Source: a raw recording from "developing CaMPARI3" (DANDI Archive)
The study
CaMPARI is a fluorescent calcium sensor that violet light converts permanently from green to red while calcium is high. It also dims reversibly when it binds calcium, the opposite sign to GCaMP. To develop CaMPARI3, the authors expressed CaMPARI1 and candidate variants in mice with viral vectors and compared them by two-photon imaging of the living visual cortex.

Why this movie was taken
It is one of many recordings in that comparison, here of CaMPARI1 from a local AAV injection (mouse C13, P60, sex unknown), in primary visual cortex, 115 µm deep by the recording's name, excited at 950 nm. The file does not say whether stimuli were shown. Left: fluorescence; active neurons should get darker. Right: the same area, with the fall below each pixel's 85th percentile, in noise units, shown as white. The clip lasts 39.73 s: 150 frames, each averaging 8 raw frames (30 Hz), about 0.27 s apart, smoothed in time (0.40 s) and space. The excerpt was placed using the authors' traces, so it is not a random sample. Motion and bleaching are uncorrected; tissue movement, bleaching, stray light, vessel shadows and noise mottle can also show on the right. Scale not recorded; the picture may be rotated or mirrored.

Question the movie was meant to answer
Does CaMPARI1 fluorescence change over time in this field and, if so, where, when, and is the change local or field-wide?

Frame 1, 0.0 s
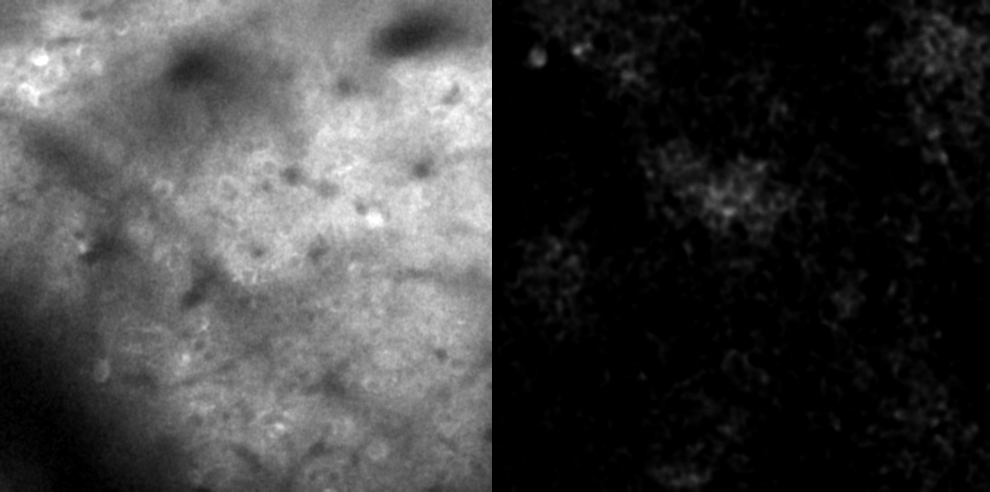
The neurons of superficial visual cortex, here probably near the layer 1 to layer 2/3 border given the 115 µm depth, make CaMPARI1 from a locally injected AAV. Spikes and synaptic input let calcium into cell bodies, dendrites and axons; the sensor binds it and dims, then should brighten as pumps and exchangers clear the calcium. The recording asks whether that reversible dimming can be followed in living tissue.

CaMPARI1 fills a dense neuropil of intermingled dendrites and axons, with some cell bodies standing out as faint rings, as expected if the sensor occupies cytoplasm and is sparse in the nucleus. Small dark spots are probably capillaries in cross-section or unlabelled cells; the larger dark patches and the dark corner are probably blood vessels or their shadows, since blood carries no sensor and absorbs light.

At this moment most of the field sits near its own bright level, so there is no field-wide calcium rise. Weak dimming is concentrated in a diffuse neuropil patch near the centre, with fainter patches elsewhere. Two members of the bright cluster are also dim: its brightest, filled soma, and a smaller ring-shaped cell on its flank, about 11% below its own bright level. They could be neurons that fired just before the clip and are still clearing calcium, but slight tissue movement would look similar, and one frame cannot show whether they recover.

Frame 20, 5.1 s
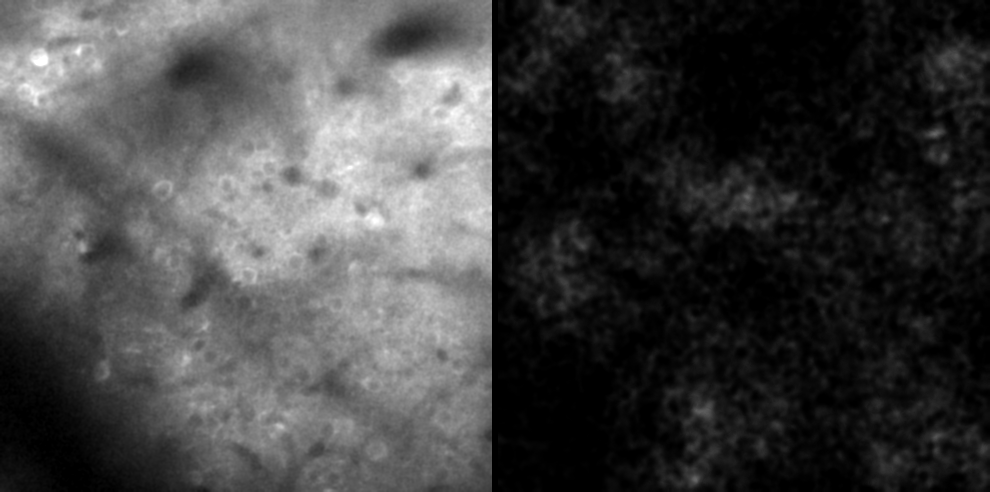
The cortical network seems to pass from a quiet spell into a weak, widespread calcium rise. For about 4 s CaMPARI1 brightens back toward its own upper level: the dimmed neuropil patch near the centre fades gradually, the brightest cell of the cluster regains its fluorescence by about 2.7 s, and the ring-shaped cell on the cluster's flank loses most of its dimming by about 3 s. This would fit calcium being pumped out and slowly leaving the sensor. Tissue slides by only a fraction of the picture's grain meanwhile, too little to darken whole somata by sideways movement, though a slight change of depth could contribute.

From about 4.3 s dimming returns as a haze over the whole field, which loses nearly 3% of its fluorescence by 5.1 s. The loss is much the same, about 3%, in most neuropil regions; the central patch looks strongest mainly because it had not fully recovered. Such breadth suggests many dendrites and axons taking up calcium together, probably from shared synaptic drive, rather than a few cells firing. A change in blood volume, brightness or depth could also dim many places at once, so whether it grows and recovers matters.

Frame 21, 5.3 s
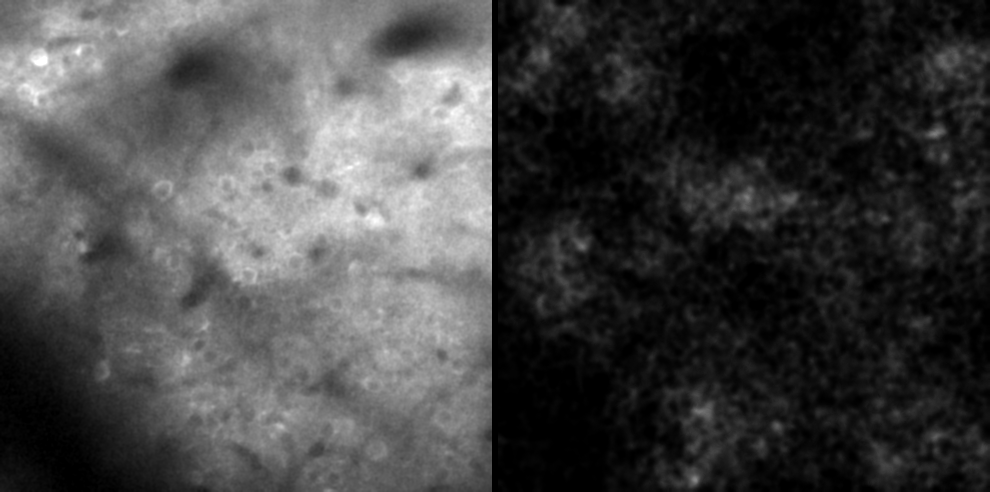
The shared calcium rise, if that is what it is, now proceeds at its fastest: CaMPARI1 loses a further 0.9% or so across the field in a quarter of a second, about as much in the central patch as in the neuropil around it. Dendrites and axons would then be taking up calcium faster than pumps remove it. Temporal smoothing makes neighbouring frames share data, so this single step supports the earlier onset only weakly. No region stands out as newly joining, because nearly all of the field is dimming together.

A compact pair of dim spots persists on the side of the field away from the dark corner, its streak-like part slightly stronger and its rounder part no stronger. This could be an active cell or process, but it has no clear ring-shaped soma. Another small spot strengthens where a bright structure borders a dark, probably vascular patch, where slight tissue movement would also cause dimming. Local firing is therefore unproven.

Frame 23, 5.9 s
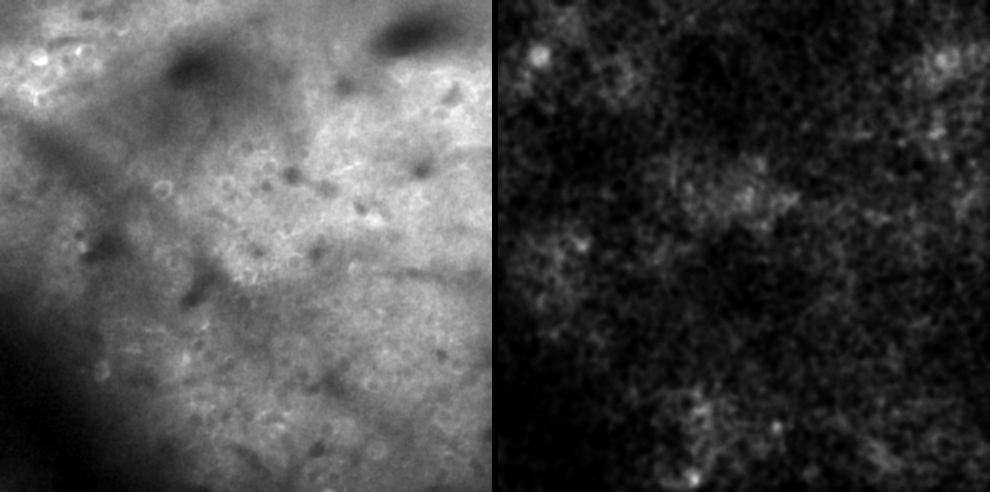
The widespread calcium rise keeps growing until about 5.9 s and only then begins to level off. CaMPARI1 falls from 3.7% to 4.7% below its level before the episode, in the central patch, beside the vascular shadows and in the haze between them alike. The slowing at the end suggests that calcium entry and removal are coming into balance in these dendrites and axons.

Against this background the brightest cell body dims, faintly by 5.6 s and clearly by 5.9 s, across a compact, soma-sized area in the bright cluster; it is the same cell that was recovering when the clip began. A burst of spikes could have raised its calcium. The cell looks filled rather than ring-shaped, so it may express heavily, with sensor in its nucleus, although its brightness is close to the display limit.

Other small bright structures dim too, including one near the field edge opposite the cluster, while some ring-shaped somata look less crisp. A slight axial shift would darken bright, compact structures first, so tissue movement is now a serious alternative. Recovery of the cell while the rims stay blurred would favour firing.

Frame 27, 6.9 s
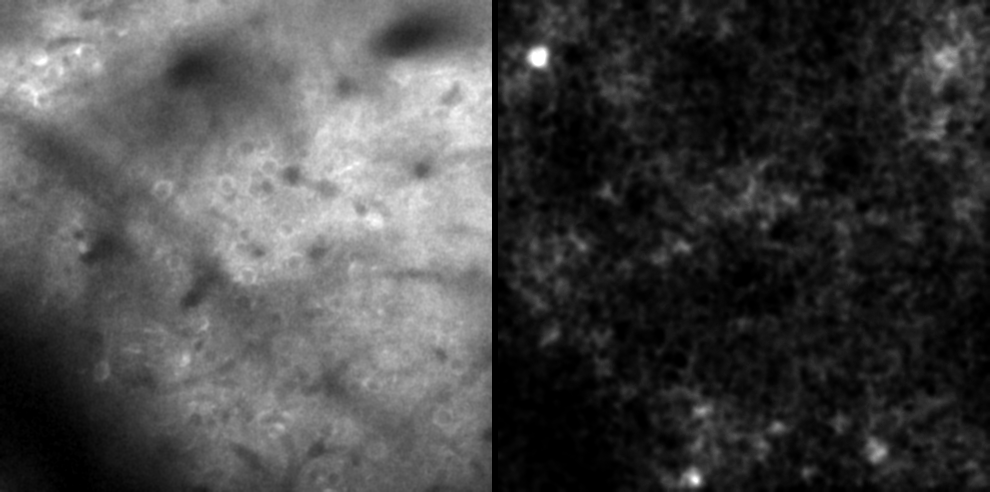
The calcium signal now looks less like a shared rise and more like a few separate cells. The brightest cell in the cluster keeps losing CaMPARI1 fluorescence, most clearly from 6.1 to 6.4 s and still by 6.9 s, as if repeated spikes were loading it with calcium. A second soma-sized site, where a ring-shaped cell lay toward the opposite corner of the field, dims clearly by 6.4 s and then holds. Meanwhile the central neuropil patch and the haze weaken modestly, so its dendrites and axons are probably clearing calcium.

Movement remains a strong rival. Several rings, including neighbours of the bright cell, become crisper as it darkens, so general blurring cannot explain its dimming. A shift in depth could, however, bring those cells into focus while carrying these two out, and a dimming arc around a probable vessel also hints at movement. Recovery of either cell without its neighbours changing would favour firing.

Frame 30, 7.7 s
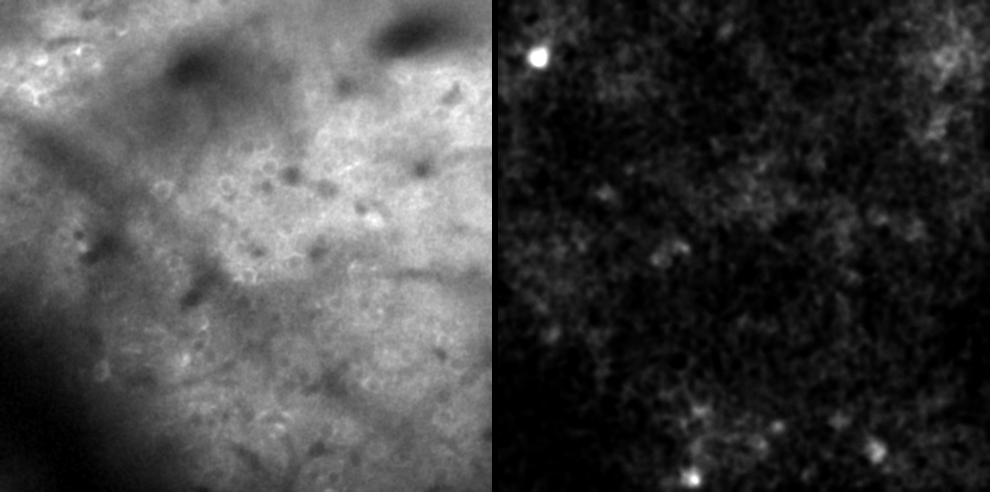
The neuropil continues to recover while the few dimmed cells do not. CaMPARI1 brightens gradually in the central patch and the haze thins from 6.9 to 7.7 s, and the patches near the vascular shadows weaken a little. Dendrites and axons there are probably clearing calcium as shared input wanes. The slow decline could also reflect calcium slowly leaving the sensor.

Against this recovery the brightest cell keeps losing fluorescence, to at least 10% below its bright level, and the compact site at the opposite edge deepens slightly, to about 24%; the ring-shaped cell's site nearby holds near 14%. Ongoing spikes could be keeping their calcium high, or their sensor may simply be slow to release it. This split argues against one field-wide cause, and the sideways movement in the field is far too small to produce it, but a lasting, uneven depth shift could still hold bright, compact cells out of focus.

Faint local dimming also strengthens slightly beside the central patch, including near a bright, filled cell, and at a pair of spots near ring-shaped somata. These changes are too small to call firing.

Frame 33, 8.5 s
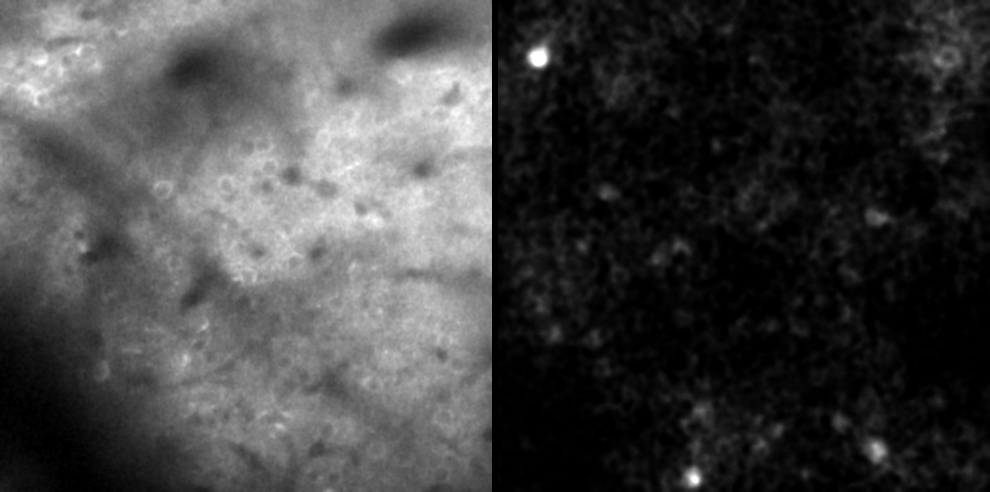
The neuropil goes on recovering while calcium probably rises in one more cell. CaMPARI1 brightens steadily across the central patch and the haze, and faintly in the patch near the vascular shadow, so dendrites and axons there are probably still clearing calcium. Against this trend, the spot at the bright, filled cell beside the central patch, too faint to call at 7.7 s, strengthens and becomes compact by 8.3 s, then holds, while the spot next to it fades. Opposite changes so close together suggest local firing, though slight movement at a bright cell bordering a dark gap could do the same.

In the fading patch near the vascular shadow, a soma-sized ring of dimming stands out, as expected of cytoplasmic sensor around a nucleus. It emerges mainly because its surroundings recover, so a new calcium rise is not shown.

The brightest cell and the two sites near the opposite edge stay dimmed; without their recovery, firing and a lasting depth shift remain unresolved.

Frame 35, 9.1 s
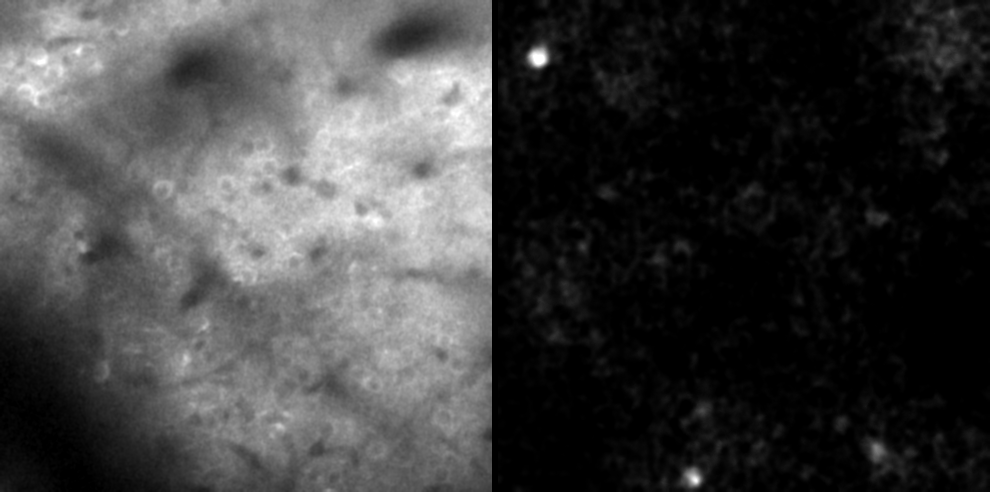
Calcium is probably falling across most of the network, now including the separately dimmed cells. CaMPARI1 brightens from 8.5 to 9.1 s over the neuropil, leaving little haze and only a faint central patch. The filled cell beside that patch, which had dimmed by 8.3 s, loses much of its dimming too. This fits a brief calcium rise being cleared, but because it recovers along with its surroundings, a shared shift in focus or brightness could contribute.

The strongly dimmed sites have turned as well. The brightest cell of the cluster and the site where a ring-shaped cell lay near the opposite edge each regain roughly a quarter of their lost fluorescence, and the deeper site at that edge about a tenth. They still lag far behind the neuropil, as expected of somata that took up more calcium, but their simultaneous turn leaves a shared cause possible and is not yet evidence for separate decay times.

The ring near the vascular shadow fades into the remaining patch, and a fainter ring lingers in the central patch, probably a soma lagging behind its neuropil rather than newly firing.

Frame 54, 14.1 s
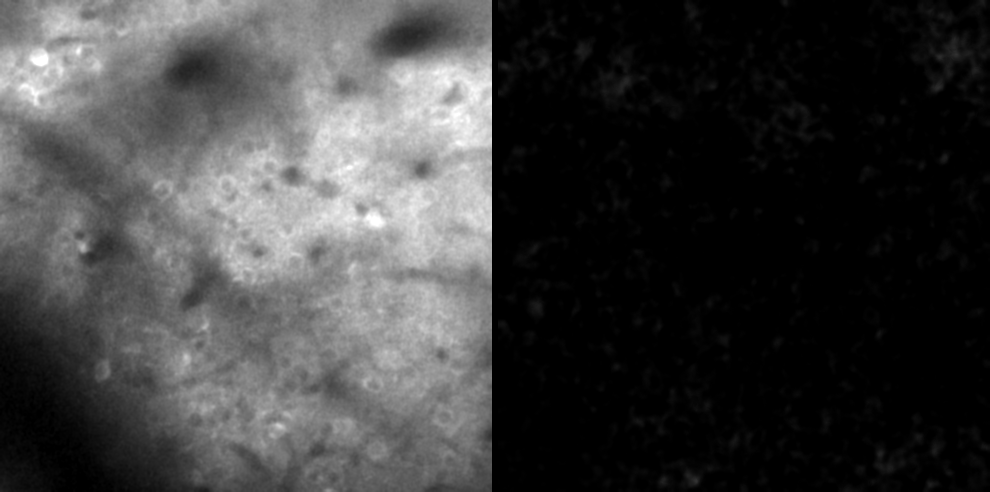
The last strongly dimmed neurons probably clear their calcium, and the network returns to near rest. CaMPARI1 in the brightest cell goes on recovering, leaves only a faint residue by 12.5 s and is back to a bright, filled soma by 14.1 s. The strong site near the opposite edge recovers more slowly, still about 11% down at 11.7 s, while the ring-shaped cell nearby keeps about 8% of dimming at 10.7 s and fades into its surroundings soon after.

The brightest cell took nearly three seconds to reach its deepest dimming, at about 8.3 s, then regained half of it in about 1.3 s and the rest over roughly three more. The drawn-out fall suggests spiking that continued for seconds; the tail fits calcium removal plus release from CaMPARI1, whose calcium unbinding is known to be slow [PMC6202339]. Its neighbours in the cluster change much less, so firing is now the better explanation, although a slow return of focus may contribute.

The central patch and haze are nearly gone by 11.7 s, after one faint shared dimming of under 1% near 10.4 s. Weak dimming persists beside vascular shadows, where noise or movement is as likely as activity.

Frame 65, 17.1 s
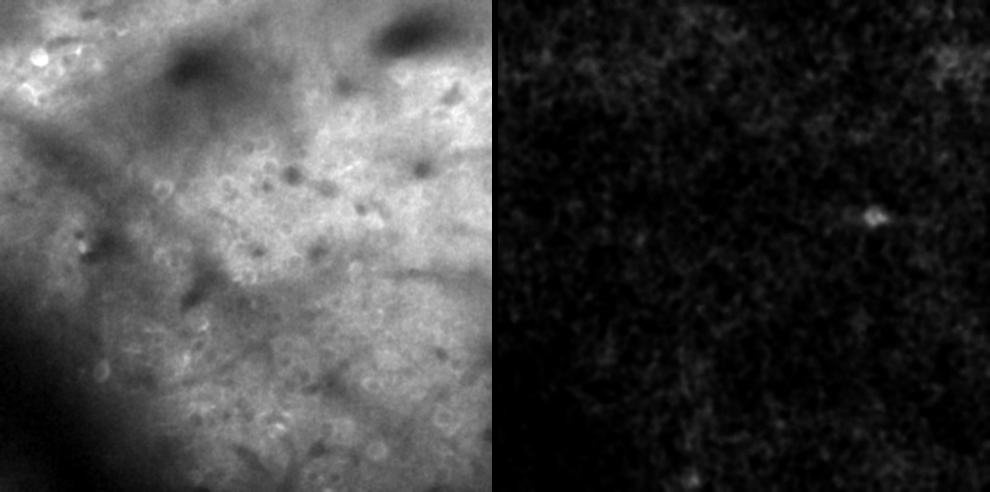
Calcium probably surges in one neuron while the network leaves its near-rest state. The bright, filled soma beside a small dark gap in the bright neuropil keeps its CaMPARI1 fluorescence until about 16.0 s, starts to fade at 16.3–16.5 s, and by 17.1 s is more than 11% down and has lost most of its contrast with its surroundings. The dimming is first a faint sideways streak and then a compact, soma-sized spot, as a burst of spikes loading the cell with calcium would produce.

A weak, mottled dimming spreads over nearly the whole field from about 16.3 s, at the same time as this cell begins to dim, but reaches only about 2% by 17.1 s. Shared synaptic drive could explain both, but the haze could also be a small drop in overall brightness. Some rings blur while others become clearer, so a depth shift may also carry the bright cell out of focus. The cluster's brightest cell stays bright, which argues against equal blurring everywhere; recovery will help decide.

The ring-shaped cell on the cluster's flank, dim at the start of the clip, dims faintly again around 14.7–15.5 s and fades, too weakly to call firing.

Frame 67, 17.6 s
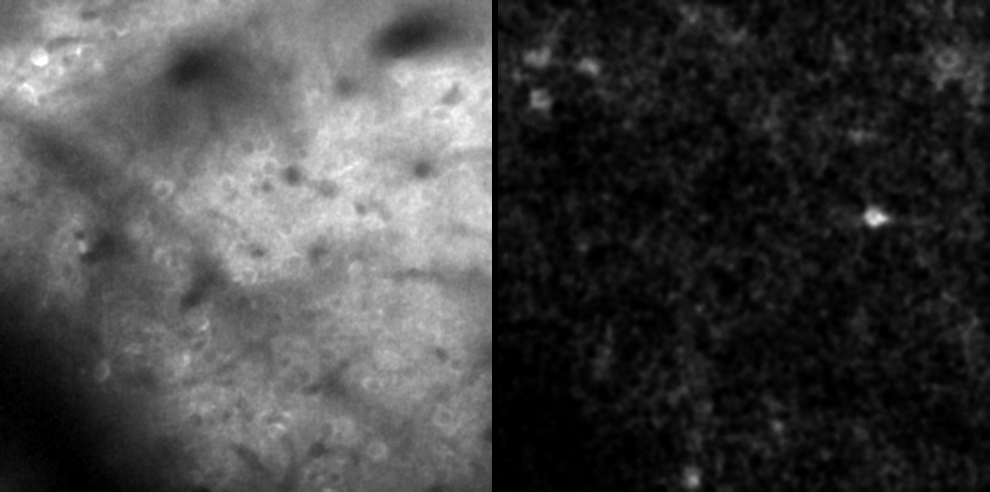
Calcium probably keeps rising in the neuron that dimmed by 17.1 s and may now be rising in several others. CaMPARI1 dims further in that soma, which has nearly merged with its neuropil, as continued spiking would produce. By 17.3 s three soma-sized spots begin to dim in the bright cluster, one of them at its brightest cell, and all three are clearer by 17.6 s. A ring of dimming also stands out beside the vascular shadow, as expected of a soma with sensor in its cytoplasm, and a compact spot at the field edge strengthens.

Shared synaptic drive could recruit these cells almost together. A small depth shift could darken bright, compact structures too, and the cluster's brightest cell, whose steadiness I used against blurring at 17.1 s, no longer supports that argument. However, the crispness of other ring-shaped somata hardly changes over this half second, which makes a general loss of focus less likely. The widespread dimming deepens meanwhile; staggered recovery would favour firing.

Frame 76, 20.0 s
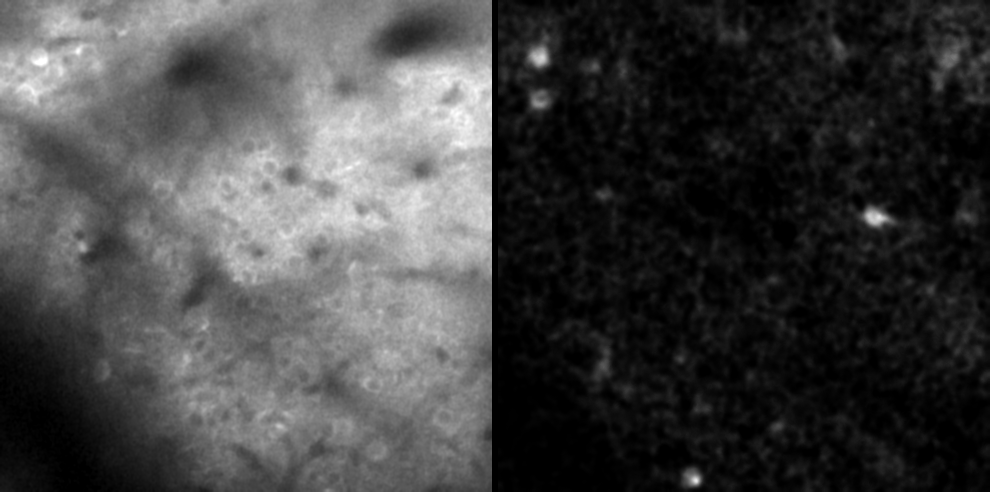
Calcium is now probably being cleared from the neuropil and some neurons but stays high in others. The field-wide CaMPARI1 mottling thickens a little until about 18.7 s, then thins by 20.0 s, as if shared input were waning. The three dimmed sites in the bright cluster part ways: the brightest cell dims further, a second peaks around 18.1–18.7 s and fades to a ring-like remnant, as expected of cytoplasmic sensor in a soma, and the third recovers about a third of its loss, little more than its surroundings. This staggered timing, while other rings keep about the same crispness, favours cell-by-cell firing over one shared depth shift, though uneven movement remains possible.

The neuron in the bright neuropil stays strongly dimmed, about 17% below its bright level, probably from continued spiking or slow release of calcium by the sensor. Its dimming tapers to one side, perhaps into a proximal dendrite. The compact site at the field edge strengthens by 18.4 s and holds. Beside the vascular shadow, the ring breaks into an irregular patch, weakening its reading as a single active soma.

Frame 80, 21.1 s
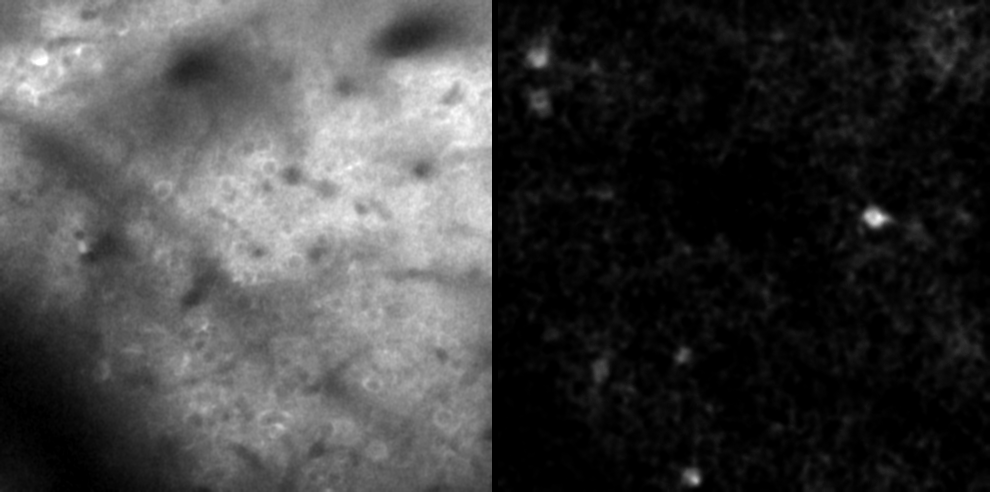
The neuropil keeps clearing calcium while a few neurons hold theirs and probably one more begins to fire. CaMPARI1 mottling thins steadily over most of the field, leaving the central neuropil almost free of dimming by 21.1 s; a diffuse patch persists near the corner opposite the dark one.

The neuron in the bright neuropil stays strongly dimmed. From 20.3 to 20.8 s its taper continues as a faint thin streak away from the soma, which supports a proximal dendrite sharing the calcium rise; by 21.1 s the streak weakens while the soma does not. Thin dendrites can clear calcium faster than somata, although a signal this faint is close to the mottling.

In the bright cluster, the brightest cell starts to recover by 21.1 s and the second fades further. Meanwhile a compact spot among the ring-shaped somata, barely above the mottling at 20.0 s, strengthens by 20.8–21.1 s. Its rise against the general recovery favours local firing, though slight movement of a small bright structure remains possible.

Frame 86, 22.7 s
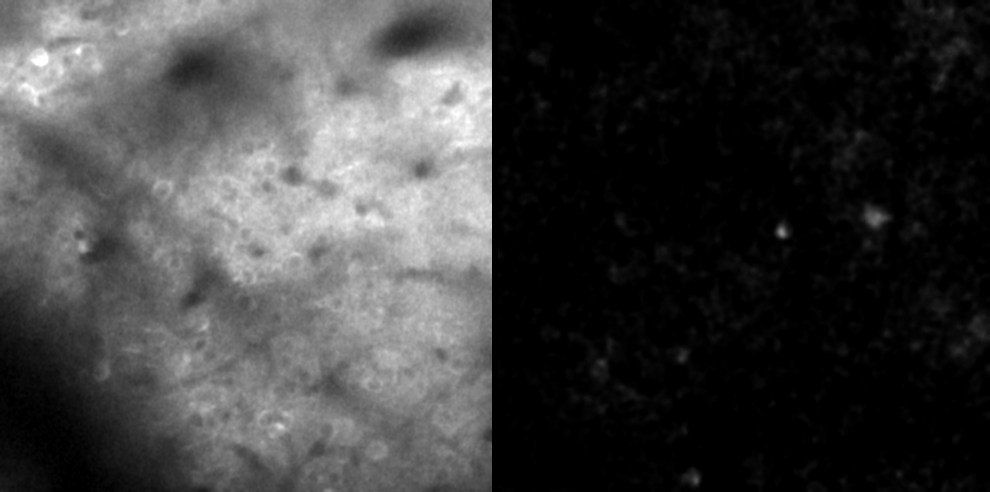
Most of the active neurons are now probably clearing their calcium together, while one new site switches on. In the bright cluster, CaMPARI1 dimming in the brightest cell and in the second cell's ring-like remnant shrinks steadily and is almost gone by 22.4–22.7 s. The neuron in the bright neuropil holds until about 21.3 s, then begins a steady recovery, but by 22.7 s it has regained only about a third of its loss and is still nearly 11% down, as expected if spiking has stopped and the sensor releases calcium slowly. The edge site and the spot among the ring-shaped somata also fade, so the latter's rise was brief. Recovery this widespread could include a shared return of focus.

Against that trend, a small spot in the central neuropil emerges at about 21.9 s and deepens to roughly 16% by 22.7 s. It lies on a small ring-shaped cell and is narrower than the other dimmed somata, so calcium has probably risen in a small cell body or part of one. Its growth while everything around it brightens favours local calcium entry; sideways movement would change it by only about 1%, though a very local depth change is not excluded.

